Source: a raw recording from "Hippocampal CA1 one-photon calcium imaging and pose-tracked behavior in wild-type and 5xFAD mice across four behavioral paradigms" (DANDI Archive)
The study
The authors imaged dorsal CA1 of freely moving mice with a head-mounted miniscope through a GRIN lens, in three open-field paradigms and a contextual fear task. The collection is for asking how CA1 cells represent place, movement, objects and context across days, genotypes and treatments.

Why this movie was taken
One of many recordings, not chosen for what it shows. A wild-type female, 7 months old, explores a round 98 cm arena with black, white and striped floor sectors, a week after a session on a plain floor. No drug is mentioned. GCaMP6s (AAV, CAG promoter) brightens as calcium rises in active neurons. Left: fluorescence, fixed contrast. Right: local dF/F above each pixel's 30th percentile, diffuse background removed, black 0 to white +18.1%; field-wide changes show only on the left. The clip lasts 59.43 s, from 288 s into the session; 178 frames, each averaging 10 raw frames (about 0.34 s). Pixels 2.53 µm. Rigid motion correction; lossy compression leaves blocky texture. The behaviour video is not shown; scoring lists 2 s mean speeds of 5 to 24 cm/s, with rearing bouts and sector visits throughout.

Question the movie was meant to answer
Which spots in the field change in calcium signal, when, and does this relate to the mouse's movement, rearing or position?

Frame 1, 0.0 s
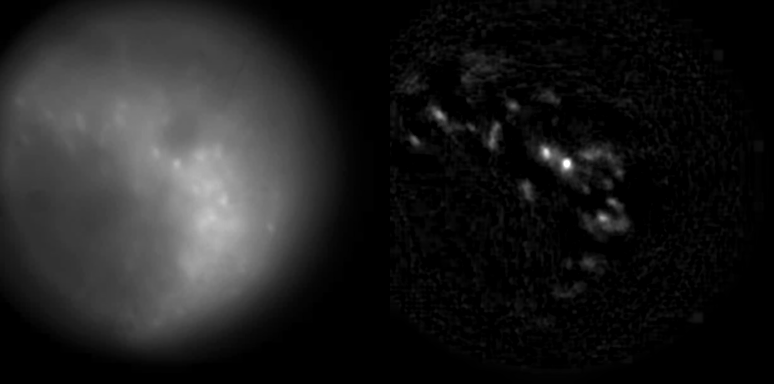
The system is dorsal CA1 in a wild-type mouse exploring a patterned arena. Pyramidal cells, probably most of the somata here, combine input from CA3 and entorhinal cortex under the control of local interneurons. In other recordings many fire in bursts at particular places, and in an open field many dorsal CA1 cells also depend on mobility or on being in the centre [PMC9744181]. Spikes open voltage-gated calcium channels, and GCaMP6s brightens as calcium binds, then fades over a second or more, so each transient outlasts its burst. The CAG promoter is not neuron-specific, so cell type is not proven. The movie shows which cells become active and when; the scored record, with the mouse now in the centre zone at about 22 cm/s and ending a brief rear, lets those times be compared with behaviour.

Activity is already sparse and uneven. Two neighbouring, soma-sized spots stand well above their baselines in dF/F, the brighter near the top of the scale, so these cells probably fired within the last second or two. A looser cluster nearby is moderately raised, its hazy patches probably blending out-of-focus cells and neuropil. Weaker spots extend along the same band of brighter raw fluorescence, while the large dim region is nearly silent, perhaps because it expresses little indicator or lies out of focus. One frame cannot show whether these signals are rising or decaying.

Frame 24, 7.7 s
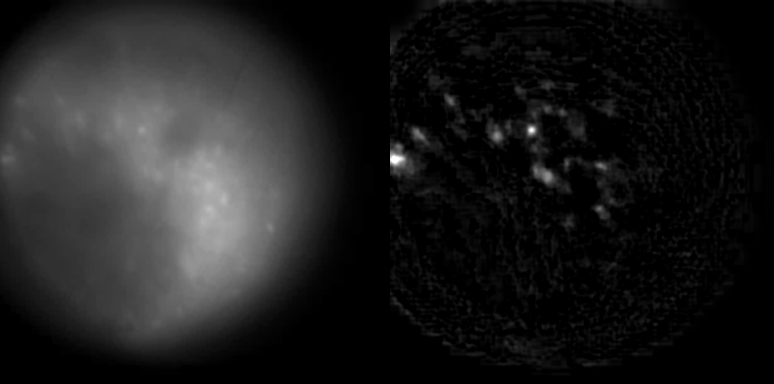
The active set of CA1 cells has turned over: early cells fade while others take over at different times. The first bright pair dims over about six seconds and is no longer distinct, a decline slow enough that the brighter cell probably kept firing for a while, although slow GCaMP6s decay contributes. Meanwhile a hazy cluster farther along the band peaks around 3-4 s and subsides, probably several overlapping cells and their neuropil.

A cell at the field edge builds from about 2-3 s to saturation by 6-8 s, which suggests calcium summing over repeated bursts. By contrast, a compact soma near the dark round patch lights up within the last 1.3 s, as expected for a fresh burst. Both also stand out in raw fluorescence, so they are not just baseline-subtraction effects.

Raw fluorescence across the whole field also steps up by about 5% at 6.7-7.1 s and falls back within 0.7 s, including in tissue with no local activity. So brief a field-wide change fits altered light collection better than slow GCaMP6s decay, though diffuse neuropil activity is not excluded.

The mouse runs at 18-24 cm/s until about 6 s, then slows to 6 cm/s beside the wall. It could have crossed several place fields, and the late soma may reflect the slowing or the wall; no rear is scored after 0.4 s.

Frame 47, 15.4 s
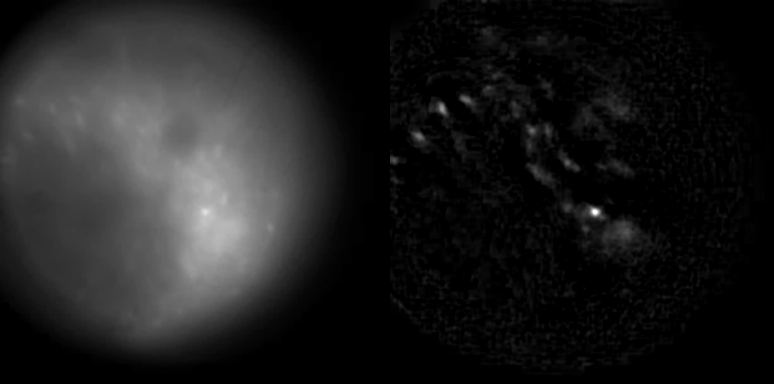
CA1 hands activity on again, and the staggered timing argues against one shared drive switching all these cells. The edge cell falls steadily from saturation to about a fifth of that level by 14 s. The compact soma near the dark patch dims to 11 s, brightens again at 12 s and stays distinct until about 13 s, so its fresh burst was followed by further spikes, since GCaMP6s decay alone cannot rise. An elongated group beside it switches on at 9.4-10.1 s, peaks near 10.4 s and then fades over several seconds, probably overlapping cells that this one-photon view cannot separate.

Two neighbouring cells toward the edge brighten within about a second of each other around 13-14 s and are already dimming. Meanwhile, a soma within the brightest tissue switches on between 12.8 and 14.1 s and is near saturation now, also conspicuous in raw fluorescence. The broad haze that has just appeared beside it is probably neuropil or deeper cells.

All three compact onsets fall while the mouse crosses the first black sector (12.6-14.5 s), as a place response would, but a rear at 12.5-13.2 s overlaps the same moments. The elongated group likewise rises during a visit to the second black sector (8.7-10.6 s) that begins with a rear, so a single pass cannot separate place from action.

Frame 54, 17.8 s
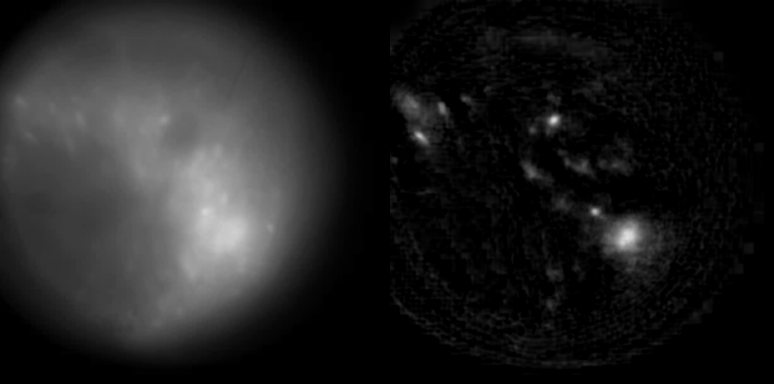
CA1 recruits a new set while the last leader falls silent. The saturated soma dims steadily over about two seconds, as GCaMP6s should once a burst stops. The haze beside it instead climbs throughout, also in raw fluorescence, and now has a bright core. That centre makes one or a few strongly firing cells slightly out of focus, with scattered light around them, more likely than the pure neuropil I allowed earlier; the slow climb suggests repeated spikes adding calcium.

A compact soma bordering the dark patch brightens from about 16.5 s to its strongest by 17.5-17.8 s, while the elongated cluster nearby peaks around 16.5-16.8 s and subsides. At the field edge, one cell brightens again amid new haze as its neighbour fades.

Two weak spots elsewhere come and go, but faint rim patterns appear then too, so slight brain motion could explain them. A rear scored at 14.3-15.9 s covers only the start of the haze's climb, which continues for two seconds after it ends while the mouse leaves the wall and slows to about 10 cm/s. Rearing alone therefore does not explain these rises; place and the falling speed remain possible.

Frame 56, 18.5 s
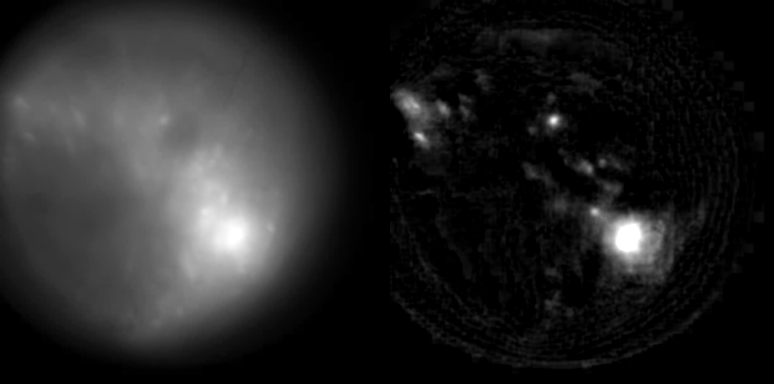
The strongly active source in the brightest CA1 tissue is still taking in calcium, and faster than before. After climbing slowly for about three seconds, its core saturates the dF/F scale within 0.7 s, and the raw fluorescence there jumps and begins to clip. Because GCaMP6s would only decay without new spikes, this steepening probably means an intense burst on top of earlier firing. The saturated core spans about 60 µm, more than twice the width of the compact soma by the dark patch. Clipping and scattered light from one defocused cell could account for that, but so could several neighbours firing together. The broad halo is probably mostly scatter, not a spreading wave of activity.

The steepening coincides with a rear scored from 17.9 s. Raw fluorescence also rises by 2-3% in tissue far from the source, so a weak field-wide change accompanies the local one. The local response remains selective: the soma beside the dark patch gains a little, the earlier leader next to the core continues to fade, and the upper field-edge cell climbs by more than half. A faint patch appearing between the elongated cluster and the core is too brief to call a new cell. Rearing is therefore a candidate drive for this burst, but one coincidence does not establish it.

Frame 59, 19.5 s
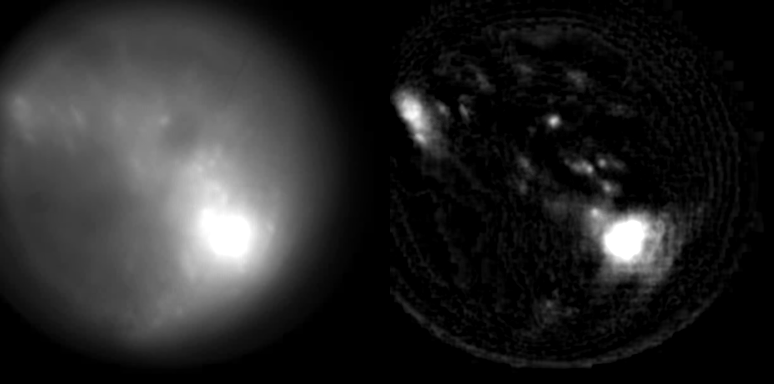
Two distant sites in CA1 are now taking in calcium together, while most other active cells hold level or fade. The strong source keeps climbing for another second: its clipped core widens to about 90 µm in dF/F, and the area clipped in raw fluorescence grows about tenfold, so its true peak is hidden. One burst followed by silence should have levelled off or begun to dim, although GCaMP6s rises slowly, so firing probably continued. The widening stays centred on the same place, which fits scatter around a brighter source better than activity spreading between cells, but recruited neighbours cannot be excluded.

At the field edge, the upper cell and the haze around it brighten steadily from 18.8 s, blending with the lower cell, probably because defocused neighbours join in. The soma beside the dark patch has begun to dim modestly, suggesting that its firing has slackened, and the elongated cluster barely changes.

Raw fluorescence keeps rising by a further 1-3% even in tissue far from both sites, so a field-wide component is present, but cells moving in opposite directions show that it does not drive them all. The paired rise runs through a rear scored until 19.7 s, at only 5 cm/s as the mouse nears the wall. It could reflect a shared response to rearing, overlapping place fields, or coincidence.

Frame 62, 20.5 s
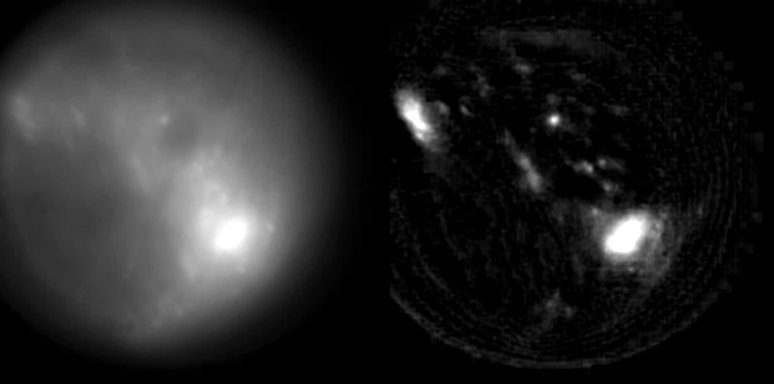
The strong CA1 source has turned over from rise to decay, so its firing has probably slackened or stopped. From 19.8 s its clipped core and halo shrink together in raw fluorescence and dF/F, as scattered light around a dimming source should. The core shrinks unevenly, from round to oblique, which makes two or more overlapping cells decaying at different rates more plausible than before, though one defocused cell remains possible. The turnover comes within a frame of the scored end of the rear at 19.7 s, and the fainter field-wide glow recedes with it, so source, glow and rear share their timing here.

The field-edge group does not follow: its lower part keeps filling in and nears saturation. The earlier shared rise therefore did not mean shared duration, which weakens a single common drive. The soma beside the dark patch recovers fully and ends above its earlier peak, so its dimming was not a lasting decline and it has probably fired again.

A narrow streak between these sites strengthens steadily from 19.8 s. It is several somata long, so an aligned row of cells or a process could produce it, but a faint rim band appears too, so a slight tissue shift along a vessel edge cannot be excluded.

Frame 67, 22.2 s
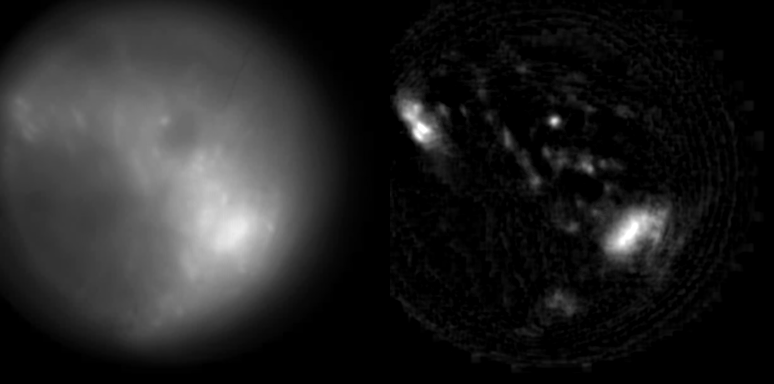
The strongest CA1 source keeps decaying over 1.7 s, as GCaMP6s should once firing drops, with no renewed rise. Its core no longer clips in raw fluorescence, and in dF/F it narrows to an oblique ridge while the shoulder toward the near field edge stays raised. Scatter from one dimming cell should shrink evenly, so the persistent shoulder favours overlapping cells with different time courses.

The field-edge group has also passed its peak, separating into two sources: the upper cell dims first while the lower stays saturated longer. The soma beside the dark patch declines only slightly, probably still firing at intervals.

Weaker recruitment continues. Patches beside the elongated cluster build from about 21.2 s, and a diffuse patch across the field strengthens from 21.8 s, probably defocused cells or neuropil. The streak fades along its lower part as the faint rim band weakens, so tissue shift remains a serious alternative to neuronal activity there.

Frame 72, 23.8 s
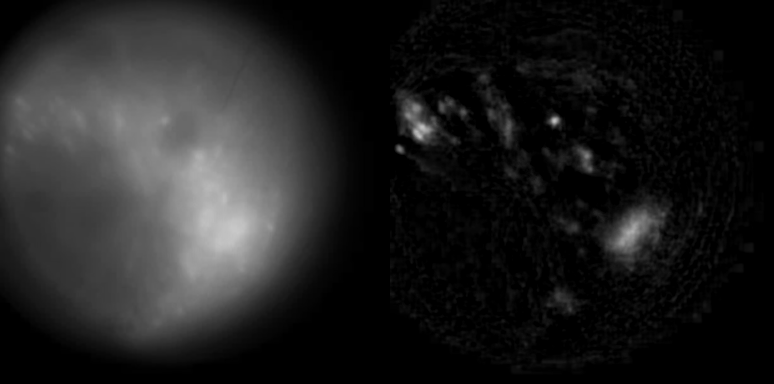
CA1's two dominant sites keep falling silent while modest new activity appears nearby. The strong source loses about half its dF/F over 1.6 s, at a pace consistent with GCaMP6s decay after firing stops or nearly stops. Its shoulder now fades along with the ridge, so the contributing cells have probably all slackened.

The field-edge group also dims and breaks into separate spots as the overlapping glow recedes. From about 22.8 s a new compact source emerges at the extreme edge just below it, and small cells on its inner side strengthen by 23.8 s. These are also visible in raw fluorescence, so fresh local firing is likely.

The streak's lower part fades while a broader patch develops around its upper part from about 23.2 s. That patch persists as the rim pattern weakens, making neuronal activity more plausible there than tissue shift. In the elongated cluster, the flanks fade around a persistent compact core, probably one or two cells. The soma by the dark patch barely dims, so intermittent spiking probably sustains it.

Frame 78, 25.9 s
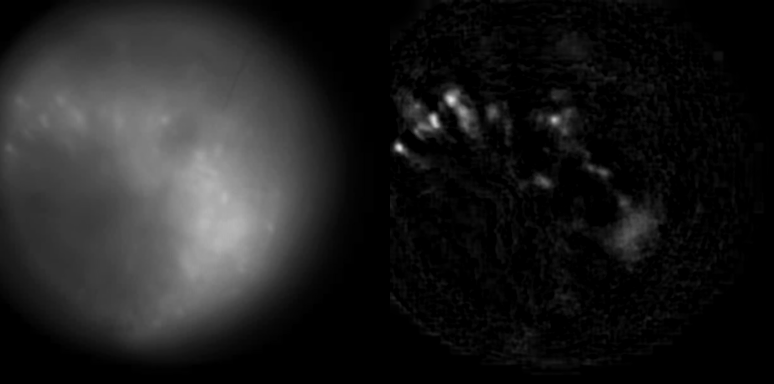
CA1's activity shifts back toward the field edge as the strongest source nears silence. That source dims steadily to a weak, diffuse glow in dF/F and fades in raw fluorescence, consistent with GCaMP6s clearing calcium without much new firing. Its oblique ridge is lost, so the remainder is probably defocused cells and neuropil.

At the edge, the inner pair builds throughout and its upper cell becomes the brighter. The extreme-edge soma strengthens too, while the older group dims before a compact spot sharpens within it by 25.9 s. This gradual, cell-by-cell rise suggests repeated local bursts, though a small focus shift could add to the late sharpening.

A small oblong source between the streak and elongated cluster emerges from about 25.2 s, probably another cell. The cluster's core, which I called persistent, has now faded. The soma by the dark patch remains active, with new haze beside it from 25.2 s; neighbouring cells or tissue shift against the patch could explain that. The streak and its broader patch mostly fade, leaving their origin unresolved.

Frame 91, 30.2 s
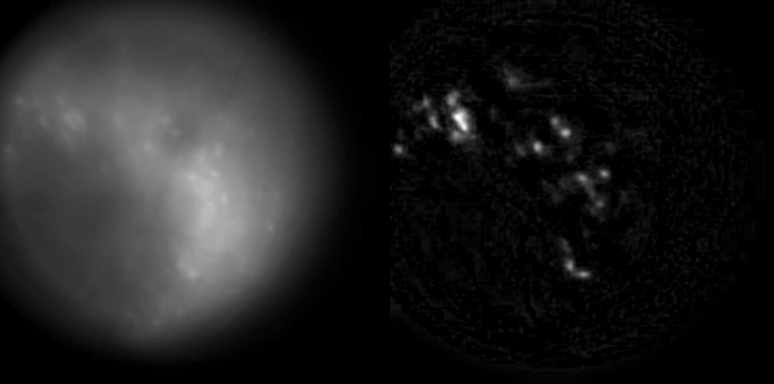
CA1 now has a more dispersed active set as the formerly dominant source falls silent: its diffuse remnant fades almost to baseline by about 29.5 s. In the field-edge inner pair, the lead passes from upper to lower cell by 26.5-26.9 s. The lower cell then saturates while the upper fades, and its bright core widens near 29.5 s as an adjoining source brightens beside it, so an overlapping neighbour has probably joined.

Elsewhere, recruitment comes in clumps. By 26.5 s, a second soma beside the dark patch resolves from the earlier haze, favouring a neighbouring cell there. An elongated-cluster cell strengthens, and two oblong sources appear along the inner border of the brightest tissue. By 28.2 s, one oblong persists with two new compact spots beneath it, and another soma emerges near the dark patch, sharpening by 28.9 s.

The first clump falls while the mouse is in the white sector (25.1-28.0 s), before any rear; the second coincides with a short rear (27.7-28.3 s) and entry into the second black sector. Place can therefore account for both, rearing only for the second. The dark patch is smallest at about 26-27 s, partly because the new soma brightens on its flank, but fixed structures elsewhere do not sharpen, so a focus shift is not needed to explain these cells. Their staggered fading also favours separate firing histories.

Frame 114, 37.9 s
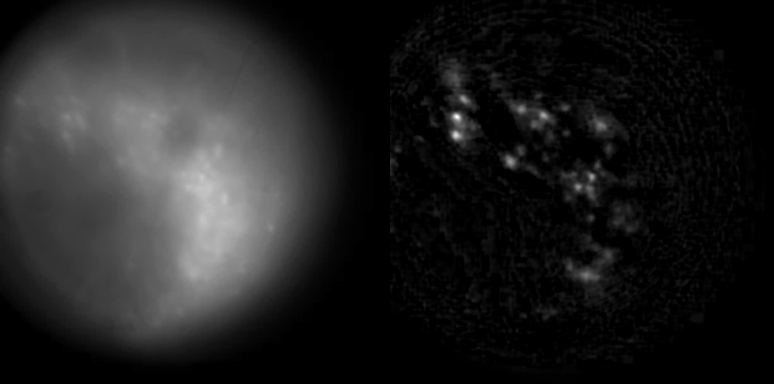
CA1 recruits a cluster at the border of the dim region, between the field-edge group and the dark patch, then lets it decay unevenly. One compact source appears there at 30.2-30.6 s and a second by 31.6 s, and an adjoining oblong source saturates by 32.9 s, also bright in raw fluorescence. The oblong part fades over about five seconds, while a soma at its end remains visible at 37.9 s. These separate time courses favour overlapping cells, perhaps with a process between them, and the slow decline suggests that firing tapered rather than stopped at once.

At the field edge, the saturated cell loses its lead by 31.6 s and the group dims. From 36.3 s two neighbours that were active with it brighten again, resolving into compact somata by 37.9 s, probably after renewed bursts, while the former leader stays dim.

Cells flanking the dark patch seem to brighten from 35.3-36.6 s, but the patch itself broadens and darkens slightly, so a focus or vessel change could contribute. The border cluster begins while the mouse runs by the wall at about 19 cm/s, before the rear scored at 32.4-33.4 s, so rearing did not start it. The edge recovery instead coincides with a rear at 35.8-36.9 s and passage from the first black to the striped sector, so place and action cannot be separated there.

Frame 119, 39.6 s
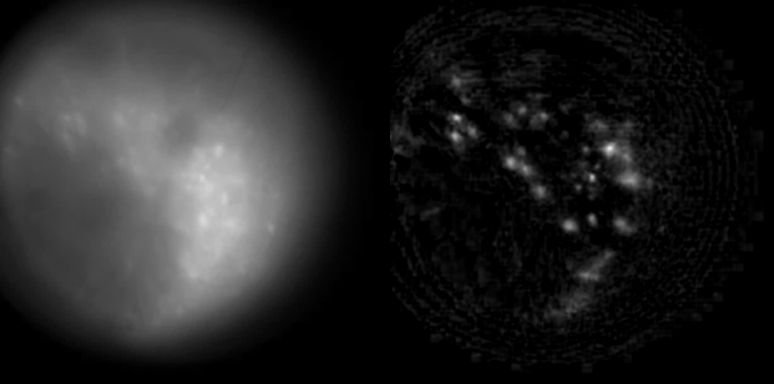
CA1 recruits several separated sites within about a second while the field-edge pair subsides. In the brightest tissue, a soma on its inner border appears at 38.9 s and is distinct by 39.3 s, as a small neighbour strengthens. Farther out, two sources below the dark patch climb fastest at 39.3-39.6 s, the upper becoming the strongest here, which suggests fresh bursts. Cells between these groups mostly fade around one persistent compact soma.

At the dim-region border, the surviving soma is joined by a second and then a third source in a row. Their separate cores favour successively activated cells over the process I suggested earlier.

The mouse rears by the wall from 38.2 s, and raw fluorescence rises at once across the whole field, by 6-10% within 1.5 s, including in the silent dim region. The dark patch keeps its size and contrast and somata do not sharpen overall, so this looks like a change in light collection or diffuse neuropil signal rather than a shift into focus. Because it is so uniform, it does not by itself produce the uneven local rises, which still favour firing. Some of these cells could respond to the rear, but others fade through it.

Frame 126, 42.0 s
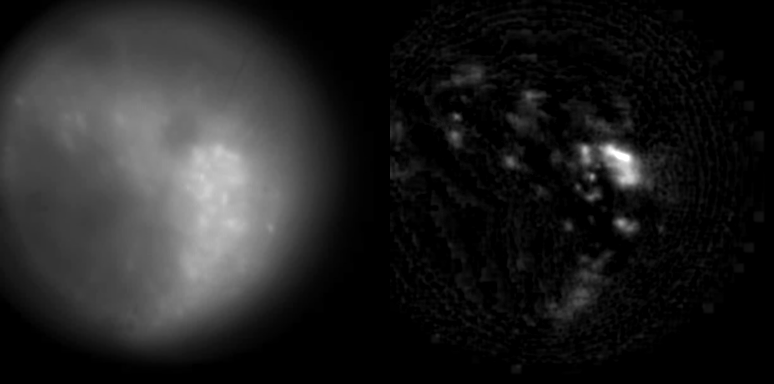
CA1 activity becomes concentrated in the two sources below the dark patch, as most cells recruited about a second earlier fade. The upper source gains a second core beside the first at 40.0 s; the two merge into a bar that saturates by 41.0 s and is also bright in raw fluorescence. At least two neighbouring cells firing strongly is likely, though a soma with a process is possible. The lower source brightens more slowly and stays high while the bar's clipped part narrows from 41.6 s, so the two probably have separate firing histories.

Just inward of the bar, a compact source appears at 42.0 s, too recent to confirm as a new cell.

The dim-region row, field-edge pair and inner-border soma dim together, the row largely within 1.4 s. The field-wide glow falls by about 6% between 39.6 and 40.3 s as the rear scored to 40.1 s ends. The dark patch changes little, so a return out of focus is not supported. That fall is faster than the fading of local sources, so it is probably not ordinary GCaMP6s decay. The bar keeps rising for a second after the rear, with the mouse still by the wall, which points to local firing not tied to the rear itself.

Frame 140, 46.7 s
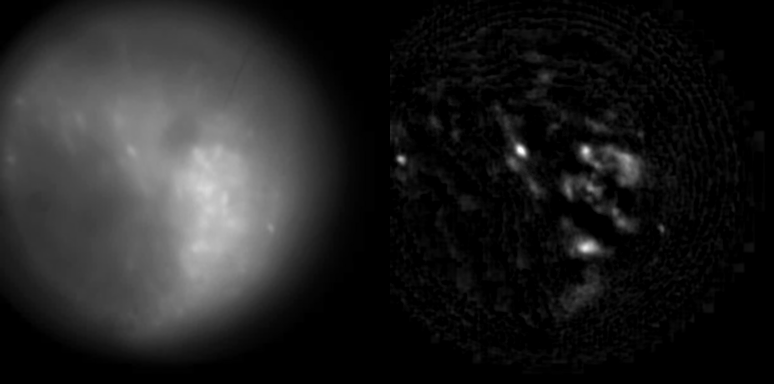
CA1 passes activity from the bar below the dark patch to several separate cells, again in staggered order. At the dim-region border, a compact soma appears by 42.6 s, saturates by 43.3-43.6 s and stays bright in both raw fluorescence and dF/F until a modest decline by 46.7 s. A single burst would probably have faded further, so repeated spiking likely sustained it. Thin streaks flanking it at 46.7 s are too recent to tell processes from tissue shift.

The bar loses its clipped core while the lower source briefly takes the lead around 43.6 s; both then fade to a diffuse glow, supporting separate firing histories. The compact source inward of the bar persists and brightens, so it is now credible as a distinct cell.

A soma at the extreme field edge becomes distinct by 45.0 s, and a source low in the brightest tissue climbs steeply between 45.0 and 46.0 s, also in raw fluorescence.

Raw fluorescence across the whole field again jumps by 5-7% at 42.3-43.0 s and is gone by 43.6 s, with the mouse by the wall but no rear scored, so such steps are not unique to scored rears. The border soma stays bright after the step ends and the later sources rise without one, so neither is a by-product of it. These onsets all precede the rear at 46.0-46.7 s, during a run that reaches about 19 cm/s.

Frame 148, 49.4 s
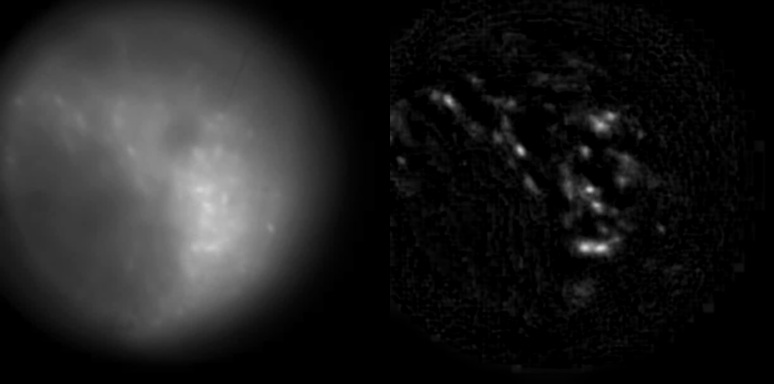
CA1 recruits neighbouring cells beside active ones while the soma at the dim-region border dims gradually, consistent with GCaMP6s decay as its firing tapers. Low in the brightest tissue, the source that had climbed steeply extends sideways from 48.0 s and gains a second core by 49.0 s, nearly matching the first, also in raw fluorescence. A second soma joining late is more likely than scatter, which should have spread evenly.

Above it, a hazy cluster gives way to two compact somata by 47.7-48.0 s, which persist but soften slightly. Beside the dark patch, a faint smear from about 48 s becomes a compact pair by 49.0 s, while the haze below it fades. Farther along the dim-region border, another soma becomes distinct by 49.0 s.

The border streaks outlast a momentary artefact, but cells, processes and a tissue edge remain possible sources. A field-wide glow climbs until 47.3 s and drops by about 5% in one frame, within the rear scored at 47.2-48.0 s. That loss of haze may help the somata stand out at 47.7 s, but image sharpness changes little afterwards. The second core, the pair by the patch and the border soma develop after this rear, with the mouse slow by the wall, so they are not explained by it.

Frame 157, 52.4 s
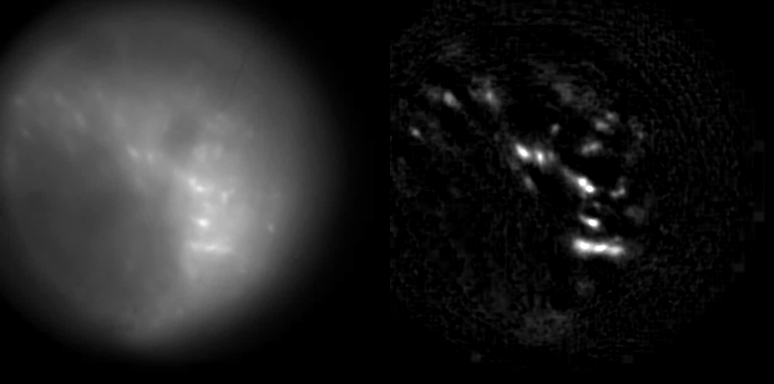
CA1 recruits a chain of cells from the dim-region border into the brightest tissue, with most onsets within about a second. Low in that tissue, the two-cored source saturates and gains a third core on its outer side by 51.0 s, so another neighbouring cell has probably joined. Just above it, a soma emerges at 50.4 s and saturates by about 51.4 s. The upper of the two compact somata brightens into a saturated double core by 51.0 s as the lower fades, implying separate firing histories.

The border soma reverses its decline by 50.4 s, so its firing had not ended, and a neighbour climbs to match it by 51.7 s. These rises also appear in raw fluorescence. The pair beside the dark patch dims.

Such clustered onset suggests shared drive. No rear is scored between 48.0 and 54.0 s, the mouse stays almost entirely by the wall at about 9-10 cm/s, and diffuse fluorescence stays flat as the chain switches on. That makes rearing, a change of speed or a field-wide optical step poor explanations, and leaves overlapping place fields along the wall or local network input more likely. The raw image gains contrast mainly where these cells light up, so focus is not needed to explain it.

